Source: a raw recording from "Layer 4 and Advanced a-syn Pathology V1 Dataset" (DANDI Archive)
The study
Alpha-synuclein preformed fibrils, which seed Lewy-like aggregates, were injected into mouse primary visual cortex (V1), and neuronal calcium was imaged there in vivo months later. Thy1-jRGECO1a mice cover the advanced stage (11-13 months).

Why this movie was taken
It is one of many recordings, not chosen for its content, and may be uneventful. Live mouse 1226 was imaged by two-photon 11 months after injection; the file does not say whether it got fibrils or was a control. The run is labelled DG, read as drifting gratings; stimulus times are not stored. jRGECO1a, a red calcium indicator in excitatory neurons, brightens when they fire and does not label aggregates. Left: fluorescence, fixed contrast. Right: same field, dF/F above each pixel's 30th percentile, black 0% to white +53%; fine speckle is noise, embossed edges are tissue motion. Excerpt of 600 of 1500 raw frames (10 Hz), 4 averaged per frame: 150 frames, 0.4 s apart, 0-59.6 s. Frames were rigidly aligned (shifts up to 10 px, so streaked borders are likely artefact) and smoothed in time and space, blurring brief or small events. Bleaching is uncorrected; spatial scale is unknown; the view may be rotated or mirrored.

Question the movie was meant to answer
Which cells or spots, if any, change in calcium signal during the visual stimulation run, when and where?

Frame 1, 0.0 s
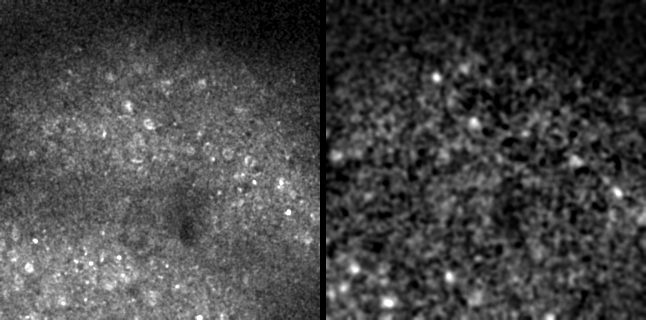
Excitatory neurons of mouse primary visual cortex are being watched in the living brain. Spikes open voltage-gated calcium channels, calcium binds jRGECO1a, and the indicator brightens within a fraction of a second. In V1 of Thy1-jRGECO1a lines the signal halves within about 0.2 s once grating-driven firing stops [PMC6181368]; smoothing stretches that here, but a signal lasting well over a second implies continued firing. In healthy V1 many of these cells fire for one preferred grating orientation or direction, while local inhibition keeps activity sparse, so successive gratings should recruit different small subsets. The study asks whether alpha-synuclein aggregates, known to disturb synapses, alter that activity after months; this animal's treatment is unknown, so nothing here can be credited to pathology.

The tissue holds scattered somata, several of them rings because the indicator is largely kept out of the nucleus, within a hazy neuropil of dendrites and axons. The small, intensely bright puncta are probably indicator trapped in lysosomes, which these lines are known to accumulate [PMC6181368], though lipofuscin is possible. The dim band with a darker core is probably the shadow of an overlying blood vessel.

Activity is already under way on two scales. Roughly ten compact sites stand out, several below the dim band and others above and beside it, and the neuropil between them is raised too, by about 13%. Without stimulus times, these could be grating responses or spontaneous firing.

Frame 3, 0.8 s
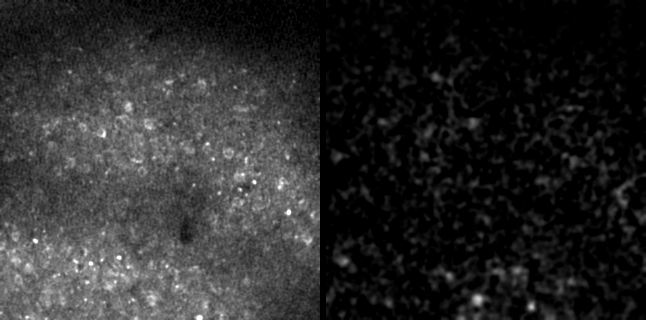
Most of the sites that were active at the start lose signal within 0.8 s, about as fast as jRGECO1a should fall when firing stops and calcium is pumped out. The leftmost sites below the dim band fade first. A neighbour holds through 0.4 s and then drops, while the sites above the band dim progressively. Against this trend, two compact sites near the lower edge strengthen and are now the clearest, so a different small set of cells or processes has probably become active.

The neuropil falls with them, from about 13% above baseline to baseline in the same 0.8 s. Bleaching is an unlikely cause, because the tissue had already been scanned for over 30 s before this excerpt begins. The fall scales with how much indicator-bearing tissue is in view: cell-rich regions lose several times more light than the nearly cell-free margin. A loss of evenly spread stray light would be equal everywhere, so it can explain only a minor part. The structures stay in place, so a focal shift is not needed either. A drop in shared synaptic and dendritic calcium as a common drive ends is the best fit, although its source is unknown.

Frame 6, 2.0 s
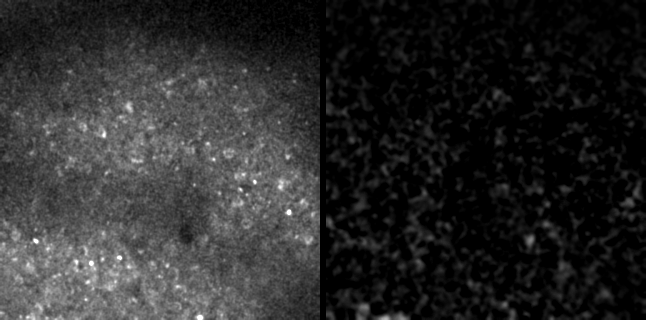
The active set turned over again and then mostly went quiet. The two sites near the lower edge weaken by 1.2 s and are lost by 1.6 s, a decay that fits calcium clearance after a short burst. Meanwhile a few sites below the vessel shadow, one near the left edge and a pair above the shadow stand out at 1.2 s. Most weaken at 1.6 s and few remain distinct at 2.0 s. These staggered, scattered rises fit brief firing by a few neurons or processes, though most are small.

One new site, just right of the dark vessel core, is faint at 1.6 s and clearer at 2.0 s. It is compact and the core itself does not move, so a cell starting to fire is likelier than a shifting shadow edge.

The neuropil stays near baseline throughout, so these cells fire without a field-wide rise. The somata and puncta keep their pattern to 2.0 s, so focus change is a weak rival here; apparent losses of ring shape are within the noise. The bright strip at the lower border is probably an alignment artefact.

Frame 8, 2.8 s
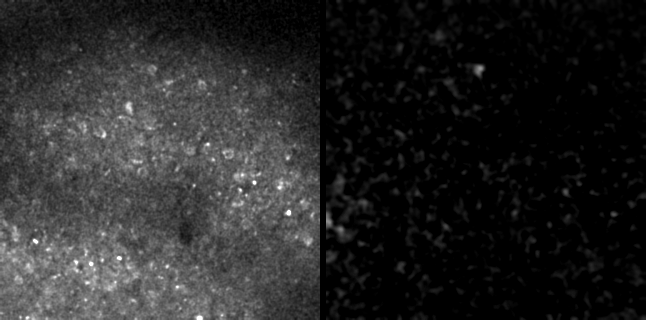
One neuron in the upper part of the tissue, well above the vessel shadow, begins firing. It is barely above baseline at 2.4 s and distinct at 2.8 s, when a ring-shaped soma appears at the same place in the fluorescence. That pattern fits calcium filling the cytoplasm around an indicator-poor nucleus. The tissue slips slightly between 2.0 and 2.8 s, but the other rings keep their sharpness and stay near their baselines, which favours real activity here. Whether a grating drove it cannot be told.

The site beside the vessel core persists at 2.4 s and is lost by 2.8 s, while the core keeps its place. That is the time course of a short calcium transient, so a cell that fired briefly is likelier than a moving shadow. Signal at the left margin peaks at 2.4 s and then spreads to a neighbouring spot, but it lies too close to the alignment border to credit to a cell. Elsewhere the neuropil is quiet, about 3% below its usual resting level at 2.8 s.

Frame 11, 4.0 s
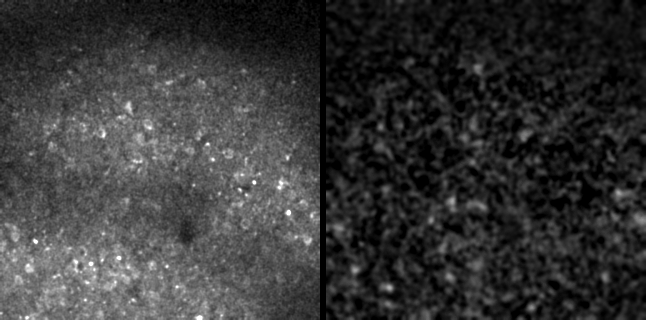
Single-cell transients now give way to a broad rise across the field. The upper neuron holds through 3.2 s, weakens at 3.6 s and is still active at 4.0 s; more than a second of signal is too long for one brief burst, so it is probably still firing. The left-margin spot is distinct at 3.2 s, stays fixed and compact at 3.6 s, and mostly fades by 4.0 s. It overlies a soma-like patch in the fluorescence, so it is likelier a neuron's transient than the border artefact suggested earlier.

From 3.6 s the neuropil brightens almost everywhere, reaching about 6% above baseline by 4.0 s. The vessel shadow and cell-poor margin gain light as well, but in proportion to how bright they are, and the tissue neither moves nor loses sharpness. A visual or arousal-driven wave of synaptic input fits this better than a focal change.

Within this rise, a lower-left soma becomes visible by 3.6 s and persists, with its dF/F rising too. Faint rings near the shadow also gain signal at 4.0 s. These cells are probably firing, since they rise above the neuropil around them.

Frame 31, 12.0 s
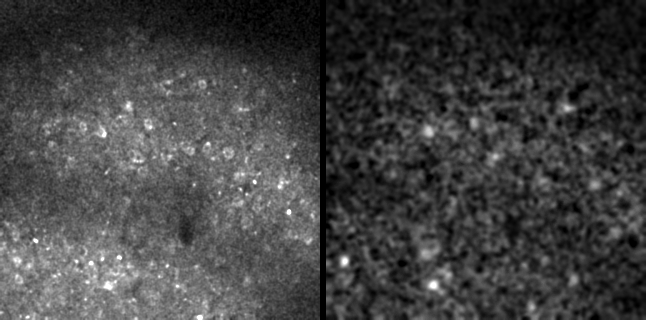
Different neurons take turns firing on top of a signal shared by the whole field. The neuropil peaks at 4.0 to 4.4, 8.0 and 12.0 s and is lowest near 6.0 and 10.8 s, which suggests a regular 4 s drive. The upper neuron rises a second time with the first peak, strongest at 4.8 s, joined by a soma just above the vessel shadow; all is quiet by 6.0 s.

A cell near the right margin leads the next rise, from about 7.2 s. At 8.0 s another soma above the shadow is strongly active, along with several compact sites to its right; it wanes by 8.8 s and is lost by 9.6 s. The lower-left soma noted at 4.0 s stands out at 8.8 s, then a cell near the left edge, above the shadow, from 9.6 to 10.4 s. A second lower-left cell stays bright from 10.0 to 11.2 s, while the neuropil sinks to baseline, so field-wide brightening cannot explain it; sustained firing can. By 12.0 s its neighbour, another soma below the shadow and one above it have risen, each matching a bright soma.

The 8.0 and 12.0 s peaks, at 12 to 14%, are about twice that at 4.0 to 4.4 s. Gratings shown at a fixed interval would produce such timing, and arousal alone would not be expected to be so regular.

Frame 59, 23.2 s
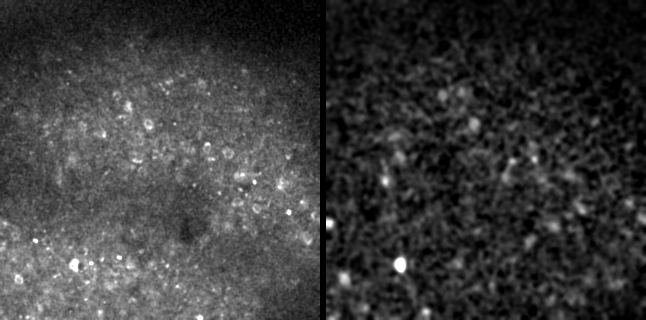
One neuron below the vessel shadow, toward the lower left, fires strongly at the end of this interval. It is faint at 22.4 s and by far the strongest site at 22.8 and 23.2 s, when its soma becomes one of the brightest in the tissue. Such a steep rise probably reflects a burst of spikes, with calcium entering faster than it is cleared. The vessel core and surrounding somata stay in place, so refocusing cannot easily explain it. Several weaker sites, including two above the shadow and one beside the bright neuron, join by 22.8 s, so a small group may share a stimulus or state change.

Other neurons had their turn earlier. A neuron below the shadow is strong near 13.2 s and one inside the dim band, left of the core, from 12.8 to 14.0 s, both while the neuropil is falling. At 16.0 s the soma above the shadow that fired at 8.0 s fires again, with a cell just left of the core. An upper site active at 0.0 s returns at 20.0 s and fades by 21.2 s.

The neuropil keeps its 4 s beat, peaking at 16.0 and 20.0 s, falling nearly silent at 22.0 s and rising again from 22.8 s. The strong cells follow or accompany these peaks, as expected if a common input pushes a few neurons past threshold each time.

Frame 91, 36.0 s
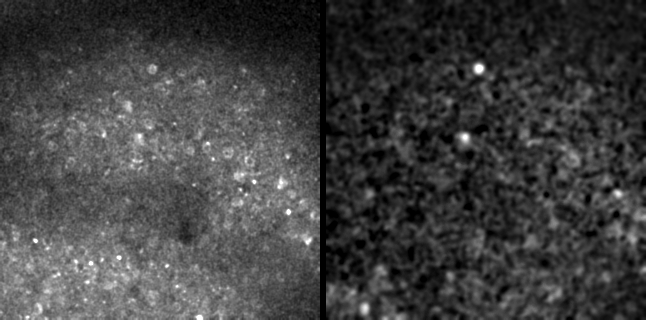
Small sets of V1 neurons again take turns firing as the field-wide signal falls and recovers. The strong lower-left cell of 23.2 s stays high through 23.6 s, dips, bursts again at 24.8 to 25.2 s and then fades. Two upper cells and one below the shadow are active near 27 s. Three compact sites below the vessel shadow are active at 32.0 s and mostly fade by 33.6 s; two of them were also active together at 12.0 s, so the same cells can be recruited as a group.

The neuron inside the dim band that fired near 13.6 s is faint at 33.6 s, joined by one toward the lower left at 34.0 s, and both are gone by 35.2 s. They rise while the neuropil is low, so general brightening cannot explain them. By 36.0 s two neurons above the shadow dominate, each matching a visible soma, the upper one ring-shaped. The site just right of the vessel core at 35.2 s is the place that brightened at 2.0 s; the core has not moved, so it is likelier a cell than a shadow edge.

The neuropil peaks near 27.6, 32.0 and 36.0 s, with lows near 29.2 and 33.2 s, keeping the beat at 4 s. Repeated gratings would fit. Evenly spread light from the stimulus screen would not, because the swing is several times larger in cell-rich tissue than in the margin.

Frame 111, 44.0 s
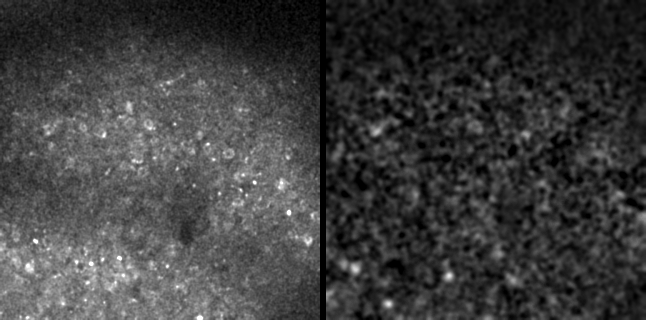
Small groups of V1 neurons keep taking turns firing within a repeating field-wide rise and fall. The two neurons of 36.0 s are quiet by 38.0 s, when the neuropil sinks to its lowest so far, about 9% below baseline. One cycle later the lower of the two, just above the vessel shadow, fires again at 39.2 s, together with a soma to the right of the shadow. Two sites toward the lower left are active at 40.0 to 40.4 s and fade at 40.8 s.

At 41.6 to 42.0 s two compact sites in the vessel shadow stand out against nearly silent neuropil, so general brightening cannot explain them; the upper one is the dim-band neuron that fired at 34.0 s. A soma near the left edge, above the shadow, is active from 43.2 s. By 44.0 s new sites, one matching a bright soma, rise below the shadow. The leftmost of these lies beside, not on, the left-edge site of 40.0 s, so neighbouring cells are being recruited in different cycles.

The neuropil peaks at 39.6 and 44.0 s and is low from 40.8 to 42.8 s, holding its 4 s period. A beat this strict points to an external clock such as gratings. In support, a spontaneous run from this mouse two months later lacks it, while a grating-labelled run from another mouse shows it.

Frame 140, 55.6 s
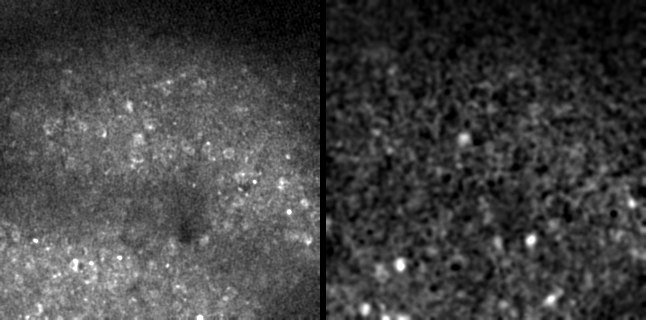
A V1 neuron in the dim band, left of the vessel core, fires strongly in two successive cycles before another set of cells takes over. At 47.2 to 48.0 s it is active with a ring-shaped soma to the right of the core, and the two are the clearest sites in the tissue. A pair of somata above the shadow follows at 48.0 to 48.8 s. At 51.6 to 52.0 s the dim-band neuron is again the strongest site. By 52.8 s it has weakened at the same spot, and it fades into noise around 54.0 s. Weaker sites appear between it and the core from 52.0 to 53.6 s, and the upper site of 0.0 and 20.4 s returns at 52.4 s.

The ring-shaped soma toward the lower left that fired strongly at 22.8 s is active at 55.2 and 55.6 s. A soma above the shadow and the one just right of the core strengthen by 55.6 s. Grating drive could recruit them together.

The neuropil peaks at 48.0 and 52.0 s and is lowest near 50.0 and 54.0 s, as a 4 s cycle predicts. The margin swings by about the same fraction as the rest but by far less light. Evenly added screen light would do the opposite, raising all regions equally and the margin most in fractional terms, so shared calcium in the neuropil is favoured.

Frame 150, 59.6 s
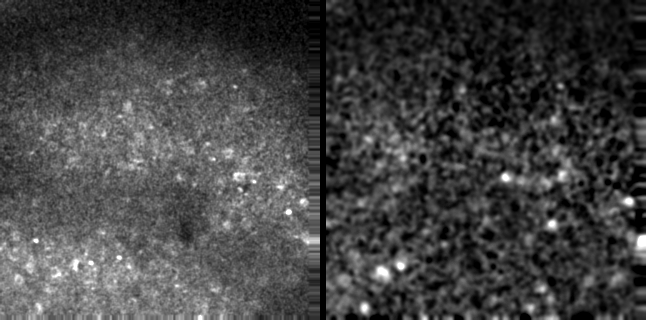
Two neurons toward the lower left, the ring-shaped soma of 55.6 s and its neighbour, are active again at 59.2 to 59.6 s after going quiet between 57.6 and 58.8 s. Their return about one cycle later could mean that both respond to successive gratings. Tissue movement makes this tentative: somata blur from 56.0 s, most at 56.4 s, and have not fully recovered when the alignment border widens, so the bright spot there is artefact.

The site just right of the vessel core outlasts the rest. It stays near its peak from 55.6 to 58.4 s, is the clearest site near the shadow at 57.6 s when the neuropil is nearly silent, and fades from 58.8 s. It overlies a faint ring-shaped soma, so sustained or repeated firing is likely, but its plateau coincides with the movement, and a change of focus may have lengthened it. A cell above and to its right is weak at 58.4 s and clear at 59.6 s. The soma above the shadow wanes by 57.6 s, as calcium clearance predicts, and fires again near 58.8 s.

The neuropil peaks at 56.0 s, the highest of the minute at about 17%, is lowest near 57.6 s and is high again at 59.6 s, again fitting the 4 s cycle.

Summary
Excitatory V1 neurons fire in small, changing groups, timed by a rhythm shared across the field. Spikes admit calcium, jRGECO1a brightens, and the signal falls quickly once firing stops. Compact sites were active at 0.0 s and had mostly faded by 0.8 s. An upper neuron rose alone at 2.8 s and again at 4.8 s. Other somata followed at 8.0, 12.0, 13.2 and 16.0 s, a lower-left neuron fired strongly at 22.8 to 25.2 s, two neurons above the vessel shadow dominated at 36.0 s, one in the dim band led at 47.2 and 51.6 to 52.0 s, and two lower-left cells were bright at 59.6 s.

Around them the neuropil rose by about 5 to 17% every 4.0 s for the whole minute, and single-cell transients clustered near its peaks. The rhythm is absent from this mouse's spontaneous run and present in a grating-labelled run from another mouse, so gratings shown at a fixed interval are the best explanation. Even screen light can supply only a minor part, because the swing is far larger in cell-rich tissue than in the margin. Altered gain is unlikely, because bright, probably lysosomal puncta swing by a smaller fraction than the neuropil beside them. Focus was steady until about 55 s; real movement followed. Treatment is unknown, so nothing here can be tied to alpha-synuclein.

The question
Scattered somata change, mainly toward the lower left, above the vessel shadow and inside it. The best cases rise against quiet neuropil or match a soma: the upper neuron at 2.8 s, lower-left cells at 10.0 to 12.0 s and 22.8 to 25.2 s, and the dim-band cell at 13.6, 34.0, 47.2 and 51.6 to 52.0 s. The cell right of the vessel core is real, but its long signal from 55.6 to 58.4 s coincides with movement, and the bright right-border spot at 59.6 s is artefact. Neuropil changes everywhere at 4 s. Timing supports visual drive for the population, but without stimulus times no single cell's response can be proved, nor tuning measured.

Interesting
1. Activity patterns 32 s apart, or eight cycles, resemble each other more than at any other whole-cycle delay up to 48 s. The upper neuron at 4.8 and 36.4 s, a cell left of the core at 16.0 and 48.4 s, an upper site at 20.4 and 52.4 s, and the strong lower-left neuron at 23.6 and 55.6 s all repeat this way. An eight-grating sequence would do this. Confidence is moderate: shuffling the cycles rarely matches it (about 1%), one other mouse shows a weaker 32 s match, but this mouse's second run does not. Align the full 1500 frames to the stimulus log.

2. A cell near the right margin brightens with 12 of the 15 neuropil peaks at the same place, while the soma above the shadow joins only some. The first may be broadly tuned or untuned, the second selective. Confidence is moderate for recurrence, low for cause. Present gratings and a grey screen in random order.

3. Neuropil cycles strongly while only a few somata fire each time, so shared input may often remain subthreshold. In other mice, V1 neuropil also answers gratings more reliably than nearby somata [PMC5519560]. Confidence is moderate. Covering the eye with the screen still on would expose any light leak; recording pupil and running would test arousal.

